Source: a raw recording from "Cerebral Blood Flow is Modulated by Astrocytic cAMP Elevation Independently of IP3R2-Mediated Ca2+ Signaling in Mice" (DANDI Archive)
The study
The authors ask whether a rise in cAMP in astrocytes, the cells that wrap brain blood vessels, changes vessel diameter in mouse cortex, and whether this needs calcium release through IP3R2. bPAC, a bacterial enzyme that makes cAMP under blue light, is expressed in cortical astrocytes by AAV.

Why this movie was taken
It is one of a set of recordings of bPAC and control mice given a 25 ms blue-light pulse; it was not chosen for what it shows. This is a bPAC mouse (C57BL/6j, female, 10 weeks, ketamine-xylazine anaesthesia). Somatosensory cortex is seen from above by one-photon macroscope. Albumin-mScarlet labels plasma, so vessels are bright; astrocytes and cAMP are not shown. Left: fluorescence. Right: smoothed change from the first 18 s (grey none, white brighter, black dimmer; -5% to +5%). Bright lines along both walls mean widening, dark lines narrowing; one bright and one dark wall means movement. Slow, even brightening can come from background bleaching. The clip runs 0 to 119.2 s, 150 frames 0.8 s apart, each averaging 4 raw frames. The pulse is expected at about 19 s but is not stored or clearly visible. Sideways shifts and broad brightness changes were corrected. Scale not recorded.

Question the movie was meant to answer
Does the diameter of the surface vessels change after the light pulse and, if so, in which vessels, in which direction, when and for how long?

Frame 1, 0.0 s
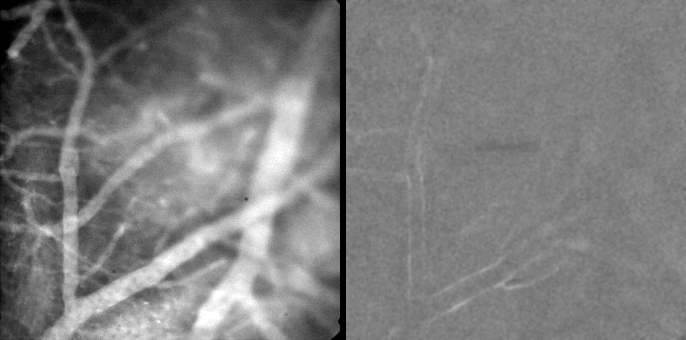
The pial vessels on the surface of somatosensory cortex feed and drain the tissue below, and albumin-mScarlet in the plasma outlines their lumens. Arteries and arterioles carry contractile smooth muscle that holds them partly constricted, so they can relax or tighten to adjust flow. Veins have little contractile muscle and mostly respond passively. Astrocytes, unseen here, wrap the vessels with endfeet that can release vasoactive signals, potassium and metabolites. The blue pulse should make bPAC raise cAMP inside these astrocytes, testing whether that signal alone reaches the muscle and changes its tone.

No pulse has been given yet, so this is resting tone under ketamine-xylazine. The tone is not perfectly steady: faint bright lines run along both walls of the long, slender trunk and of the oblique vessel it joins, so both are slightly wider now than their average over the first 18 s. This probably reflects spontaneous vasomotion or slow drift in tone, and it marks them as likely arteries. The broad, blurred trunk that the oblique vessel crosses shows no clear wall change and is probably a vein. Any later response must exceed this baseline fluctuation in the same arteries.

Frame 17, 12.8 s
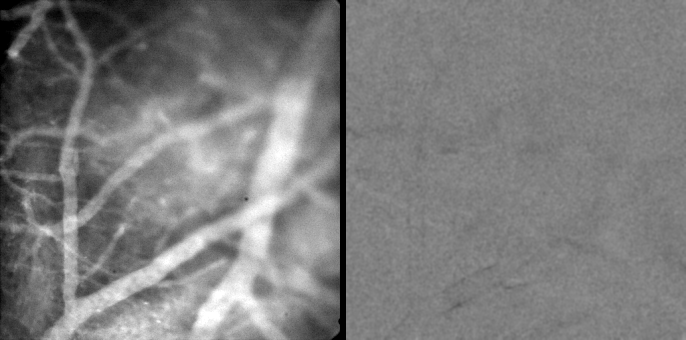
The arteries tighten slightly on their own before any pulse. The oblique vessel, the small branch beside it and the slender trunk lose their early widening within the first 3 to 4 s, and from about 7 to 15 s both arteries sit roughly 1% below the 18 s average, a total swing of 3 to 4%. The dark wall lines are clearest on the oblique vessel and fainter on the trunk. The broad presumed vein keeps its width, which argues against a focus change as the cause.

The smooth muscle is probably adding a little tone, as in spontaneous vasomotion, where calcium in coupled muscle cells rises and falls. Less than one full cycle is visible, so a slow drift in anaesthetic state or blood pressure is equally possible. Because the reference is the average of this same period, early widening and later narrowing partly mirror each other. The shift sets the size and pace that a response to astrocyte cAMP must exceed.

A separate set of blurred vessels that cross the pial arteries already flickers: one horizontal branch is dim at 0 to 2 s and bright at 4 to 7 s across its lumen, so its blood content probably varies at rest too.

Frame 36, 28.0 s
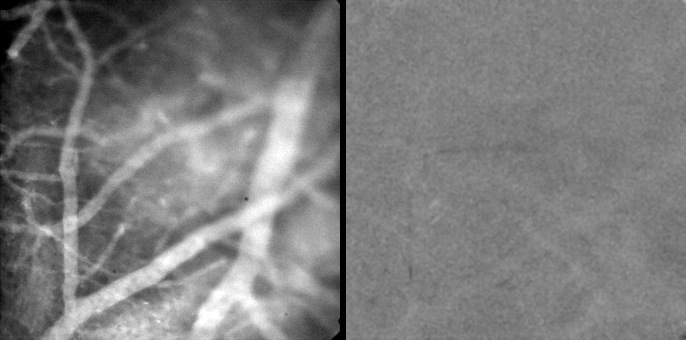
The arteries relax briefly and then return to about baseline. The earlier narrowing lasts until about 16 s; by 17.6 to 18.4 s both vessels are already about 1% wider than the 18 s average. The widening peaks at 21.6 s, when both walls of the slender trunk and the oblique vessel are bright and the lumens are about 2.7% wider. By 25.6 s it is weaker and patchier, and by 28 s it has gone, leaving only hints of narrowing. The trunk of the broad presumed vein shows no clear wall change.

The peak falls just after the expected pulse, but the widening starts before it, and its size matches the widening at 0 s. Widening, narrowing and widening again now span about one 20 s cycle, which favours slow vasomotion over a one-way drift. A small contribution from astrocyte cAMP, or a direct effect of blue light on muscle, cannot be excluded. So far no sustained response stands out from the baseline swings.

The blurred vessels crossing the arteries keep flickering: around 22 to 24 s two diagonal bands brighten along their lumens while another branch dims, probably as the mix of plasma and red cells changes.

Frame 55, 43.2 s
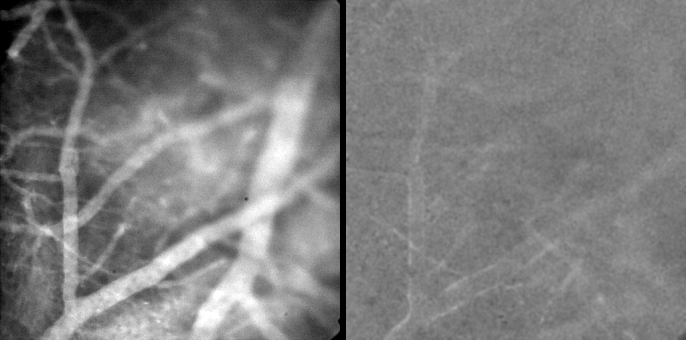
The arteries keep swinging between slight relaxation and slight tightening, without settling into a sustained response. After near-baseline calibre at 30.4 s, the oblique vessel and its side branch begin to widen, the slender trunk joins them, and both peak together near 35 s at about 2%. At 37.6 to 38.4 s both are about 1% below baseline, with dark walls on the trunk and part of the oblique vessel. They widen again to about 2.6% at 42.4 s and remain visibly wide at 43.2 s.

These two widenings are only 7 to 8 s apart, so the swings are not a regular 20 s cycle. Coupled smooth muscle probably still drives them: the two arteries change together while the trunk of the broad presumed vein does not. If astrocyte cAMP is acting, it has not yet produced a clear, lasting change in arterial diameter.

The venous side begins a different, slow change. One edge of the presumed vein's lower limb stays faintly bright, and the tributary joining it is now about 2 to 3% wider than in the baseline, building since shortly after the expected pulse. This could be passive filling, but it lies in a corner where the tissue is drifting slightly, so the change is uncertain.

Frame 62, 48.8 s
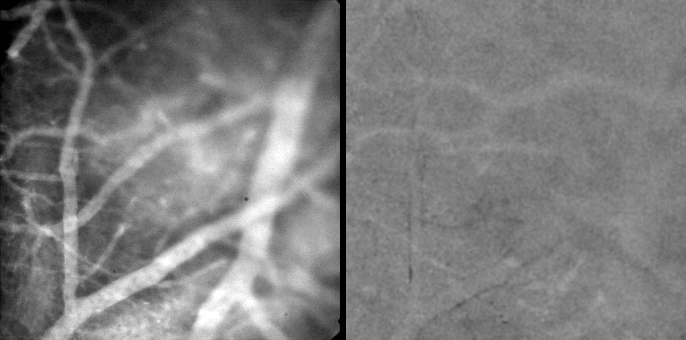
The arteries swing back from slight relaxation to slight tightening. The widening of the slender trunk and oblique vessel fades by 45.6 s, when both fall just below baseline, and a short dark stretch appears on one wall of the trunk just above their junction at 46.4 s. By 48.8 s the dark lines extend up the trunk, stronger on one wall but visible on both, and the two arteries are about 1.7% narrower than baseline. In the oblique vessel the dark line is strongest on the lower edge and along the small side branch, but the vessel is measurably narrower too.

Smooth muscle probably regained tone within about 6 s, as in the earlier swings. The narrowing is slightly deeper than at 12.8 s, but one brief trough about 30 s after the expected pulse cannot be tied to astrocyte cAMP.

The lower branch of the blurred network that crosses the trunk brightens across its lumen at 44.8 s and again at 48.8 s, together with the vessel it runs into. This flickering is not evidence of dilation. The trunk of the presumed vein shows no clear wall change; only its tributary stays about 3% wider.

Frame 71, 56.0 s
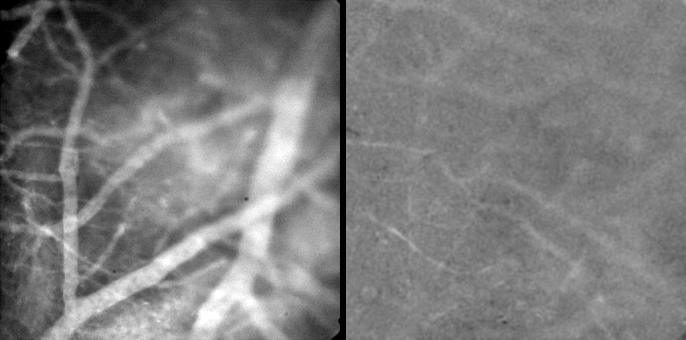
The arteries lose the tightening seen at 48.8 s and settle near resting calibre. Dark wall lines persist on the lower trunk and oblique vessel at 49.6 s, but they have gone by 51.2 s; both vessels are about 1% wider at 52 to 53 s and back near baseline by 55 to 56 s. Narrowing that reverses within about 2 s fits another brief tone swing, and argues against a lasting constriction driven by astrocyte cAMP, now about 37 s after the expected pulse.

The stronger signal lies in the blurred vessels that cross the arteries. At 49.6 s the lower branch of the network and the vessel it joins are bright. At 56 s the thin branches crossing the slender trunk brighten along their lumens, and two diagonal bands cross the oblique vessel without following its walls; the same bands brightened more weakly at 22 to 24 s, so this is recurrent. These are probably vessels at another depth, perhaps dural, briefly carrying more labelled plasma and fewer red cells. That would change lumen brightness without dilation. The trunk of the presumed vein shows no clear wall change, and its tributary stays about 3% wider.

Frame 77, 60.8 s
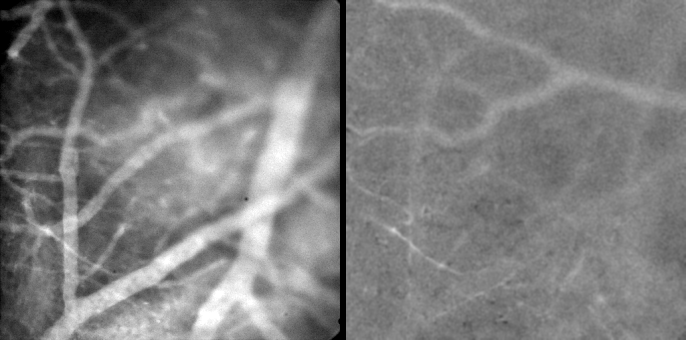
The strongest activity lies in the branching network of blurred vessels that cross the pial arteries, where blood composition seems to change rather than calibre. The diagonal bands seen at 56.8 s have gone by 57.6 s. The lower branch then begins to brighten, and by 59.2 to 60 s the lower, middle and upper branches are bright across their full width, with an intense spot at the far end of the lower branch at 60 s. At 60.8 s the middle branch has faded, the upper and lower branches peak, and the common vessel they join brightens sharply for the first time in this episode. The branches lead the common vessel by about a frame, as if plasma-rich, red-cell-poor packets had moved toward the junction. Separate branches changing at different moments argues against a focus change and favours intermittent, slow flow, probably in dural or superficial veins, though their identity and flow direction remain guesses. The same kind of flicker occurs in a crossing network of a control mouse without astrocyte bPAC, so it needs no cAMP.

The arteries stay near resting calibre, apart from a single-frame widening of about 2% at 60 s. About 41 s after the expected pulse, no arterial response attributable to astrocyte cAMP is evident.

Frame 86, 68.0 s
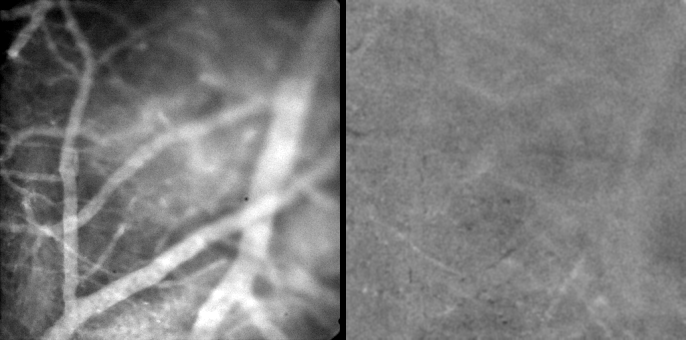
The arteries stay near resting calibre, while the plasma-rich episode in the blurred branching network ends. The branches and their common vessel that were bright at 60.8 s are back to baseline by 62.4 s, and only a faint trace appears along part of one route at 68 s. Clearance in under 2 s fits a passing packet of red-cell-poor blood better than widening, which would have left paired wall lines. The thin branch crossing the slender trunk stays brighter for longer and is fading by 68 s, so its blood composition probably recovers more slowly.

At 63.2 to 64 s the slender trunk and the oblique vessel brighten across their lumens and are about 1% wider, then return to baseline by 65.6 s and dip about 0.7% below it by 68 s. This is a small tone swing, partly overlaid by added plasma signal. The trunk of the presumed vein shows no paired wall change, but its tributary has widened slowly and steadily to about 5%. About 49 s after the expected pulse, there is still no sustained change in arterial diameter that could be credited to astrocyte cAMP.

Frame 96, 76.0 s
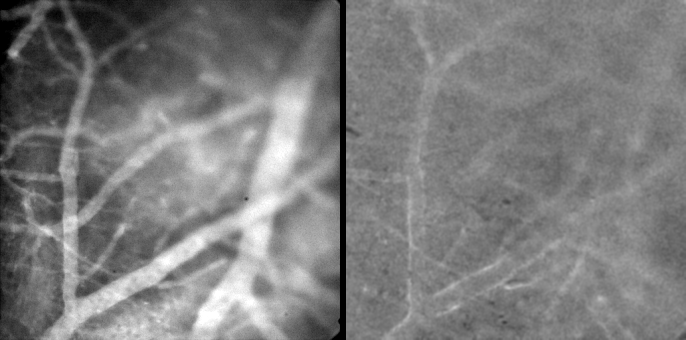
The arteries relax together, about as strongly as in their earlier widenings. They start slightly narrow at 68.8 s, widen to about 2% by 72.8 s, slip back to 1% at 74.4 s and reach about 3% at 76 s, against 2.7% at 21.6 s and 2.6% at 42.4 s. At 76 s the oblique vessel has bright lines along both walls and its side branch has also brightened. The trunk's lower part is brightest on one wall but has no dark line opposite, so a sideways shift does not explain it. Its upper part and fork brighten more diffusely, which fits widening with some added plasma signal. The trunk of the broad presumed vein shows no paired wall lines, as expected if muscle tone is falling in the arteries; its tributary keeps widening slowly, to about 6 to 7%.

Smooth muscle is probably losing tone in two steps over about 7 s. This comes about 57 s after the expected pulse, so a delayed effect of astrocyte cAMP is possible, but the size is that of earlier swings, one of which began before the pulse. Persistence would favour a response. The blurred crossing network also brightens again from 69.6 s, without following the arterial walls.

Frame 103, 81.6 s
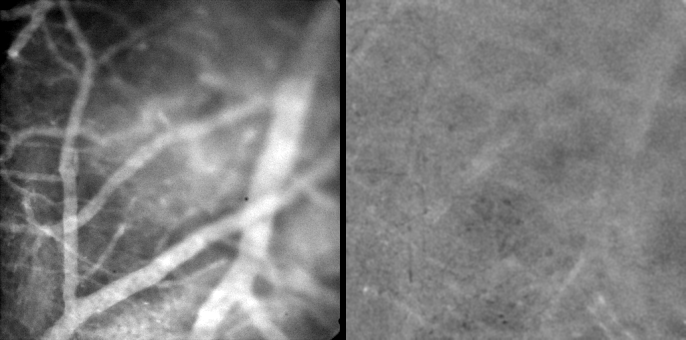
The arteries hold their widening briefly and then tighten past resting calibre. Bright lines still flank the oblique vessel and mark the slender trunk at 76.8 s, weaken at 77.6 s and recover at 79.2 s, when both vessels are again about 2.7% wider than baseline. Tone then returns fast: width falls by about 4% within 2.4 s, and by 81.6 s both arteries are about 1.2% narrower than baseline, with thin dark lines on the slender trunk. About 62 s after the expected pulse, a relaxation that reverses into constriction fits another spontaneous swing of smooth muscle tone better than a lasting response to astrocyte cAMP, although a brief delayed effect remains possible.

The presumed venous side behaves differently. The tributary joining the broad vein is now about 8% wider than in the baseline, with bright lines along both walls, and one edge of the vein's lower limb stays bright as the arteries constrict. This change has built slowly since shortly after the expected pulse and does not follow the arterial swings. Passive filling could explain it, but the tissue in that corner is also drifting slightly and its focus is changing, so it is not secure.

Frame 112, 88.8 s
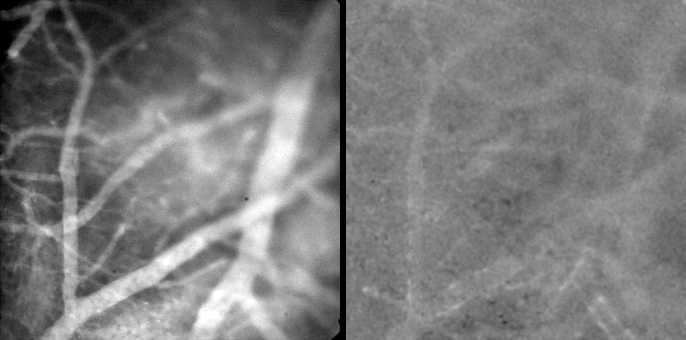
The arteries stay slightly constricted, then relax weakly. From 81.6 to about 85 s both remain roughly 1% below baseline, deepest at 82.4 s; a dark line lies along the lower trunk and another briefly along part of the oblique vessel's upper edge. The faint, diffuse brightening of the trunk at this time fills its lumen without moving its walls outward, so it is probably added plasma signal. Width returns to baseline by about 87 s and reaches only about 1% at 88 to 88.8 s, when the trunk brightens along most of its length and bright lines appear mainly along the oblique vessel's lower edge and side branch. About 70 s after the expected pulse, alternating constriction and weak relaxation fits recurrent tone swings better than a sustained cAMP response.

The presumed vein's lower tributary shows two parallel bright lines and is now about 9% wider than in the baseline. This persists while arterial tone varies, perhaps reflecting slow passive filling. The bright edge of the lower limb persists as well, but its opposite wall shows no matching line, and slow tissue drift or a focus change remains possible.

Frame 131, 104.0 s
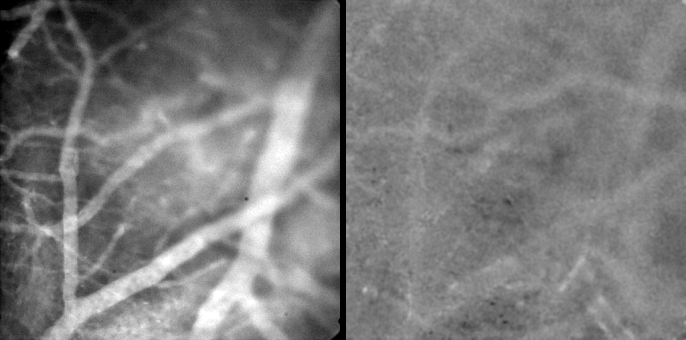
The arteries relax once more and regain tone within about 5 s. The slight widening at 88.8 s gives way to about 1% narrowing at 92 s. Both vessels then widen from 93.6 s and stay about 2 to 2.5% wide from 94.4 to 99.2 s; by 98.4 to 99.2 s bright lines flank both walls of the oblique vessel and its side branch is bright, which is clear widening. The lines weaken from 100 s, and by 104 s both arteries are within 1% of resting calibre. The strong relaxations near 21, 42, 76 to 79 and 95 to 99 s are spaced by roughly 20 s or multiples of it, with weaker swings between. This is slower and less regular than the roughly 0.1 Hz arterial oscillation reported in anaesthetised mice, part of which follows neural activity (PMC12285523). About 80 s after the expected pulse, recurrent tone swings still explain this better than lasting cAMP-driven dilation.

The presumed vein's bright lower edge and its tributary's paired lines persist throughout, with the tributary about 10% wider than baseline, so they do not follow arterial tone; slow passive filling or drift remains possible. At 104 s the blurred crossing network brightens again, probably from passing plasma-rich blood.

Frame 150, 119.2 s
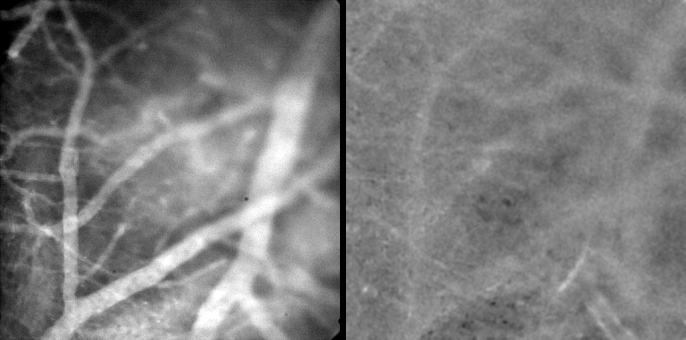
The arteries relax again and begin to regain tone as the recording ends. Both are at or just below baseline at 108 s, then stay about 1 to 2% wider from 109.6 s, rising to about 2.9% at 117.6 s. At 112 s the trunk's lumen brightens as much as its walls, so part of that signal is added plasma or slow drift in brightness. At 116.8 s bright lines flank the oblique vessel and mark the trunk, strongest on one wall with no dark line opposite, so both are wider. By 119.2 s width has fallen to about 1% above baseline. This is the longest spell of widening, but it is already reversing.

The presumed vein's tributary levels off at about 11% above its baseline width, perhaps slow passive widening, though drift or focus change could contribute.

Overall, for 100 s after the expected pulse, the arteries show brief, reversible widenings and narrowings but no sustained change in diameter. The widenings are about as large before 72 s (up to 2.7%) as after it (up to 3.1%), so there is no clear sign that cAMP strengthened vasomotion. An artery in a control mouse swings at least as widely, which makes spontaneous change under anaesthesia a sufficient explanation.

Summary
Pial arteries set blood supply to the cortex through smooth muscle tone, which astrocyte endfeet can influence; veins follow mostly passively. Here the slender trunk and the oblique vessel, probably arteries, never held a steady calibre, and they changed together while the trunk of the presumed vein did not. Before the expected pulse they went from about 2.6% wide (0 s) to about 1% narrow (7 to 15 s), and were widening again by 17.6 s. Afterwards they peaked about 2 to 3% wide at 21.6, 35, 42.4, 76 to 79, 95 to 99 and 117.6 s, with a weaker rise at 88 s, and narrowed by 1 to 2% near 38, 49, 82 and 92 s. Each swing reversed within seconds. This fits fluctuating muscle tone, probably vasomotion. A blurred network crossing the arteries flickered throughout, before the pulse too, and most strongly at 56 to 61 s, probably from changing plasma content rather than dilation. From about 21 s a tributary of the presumed vein widened slowly, by about 11% at the end. Neither astrocytes nor cAMP were imaged.

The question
Partly. The presumed arteries (slender trunk, oblique vessel and its side branch) change diameter after the expected pulse, but only in brief swings of about 3% wider to 2% narrower. They are near resting calibre at 56 and 104 s and narrowed at 48.8 and 82 s, so no sustained dilation or constriction is visible for 100 s. The 21.6 s widening began before the expected pulse and matches that at 0 s. An artery in a control mouse swings at least as far (about 3.5% either way), so these changes need no astrocyte cAMP. The only lasting change is in the presumed vein's tributary: about 2% wider by 22 s, then a slow rise to about 11%. Its onset is close to the expected pulse, but the tissue in that corner also drifts and changes focus, and some blurred control vessels show slow apparent width drifts, in the narrowing direction, of similar size. The pulse is unconfirmed and the baseline is short, so a small or late effect remains possible.

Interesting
1. The arteries' strongest relaxations are spaced by about 20 s or multiples of it, with weaker swings between, and the expected pulse lands on a relaxation that had already begun. Averaging a single trial around the pulse could therefore mistake an oscillation for a response. I am fairly sure of the timing, less sure that the rhythm is stable. Repeated pulses at random phases, with minutes of baseline, in bPAC and control mice, would test it.

2. Branches of the blurred network brighten at different moments, most strikingly at 59 to 61 s, and the branches lead the vessel they join. Intermittent flow of red-cell-poor blood, perhaps in dural vessels, could explain this. I am fairly sure it is not simple widening, because whole lumens brighten without paired wall lines, and similar flicker in a control mouse shows it does not need bPAC. Vessel identity and flow direction are guesses. Labelled red cells with depth-resolved two-photon line scans would test it.

3. The presumed vein's tributary widens slowly from about 21 s to the end while arterial tone swings. This could be slow passive filling, but drift or focus change is a strong alternative. Confidence is low. Focus-tracked diameter measurements with venous flow, compared with control mice, would separate them.

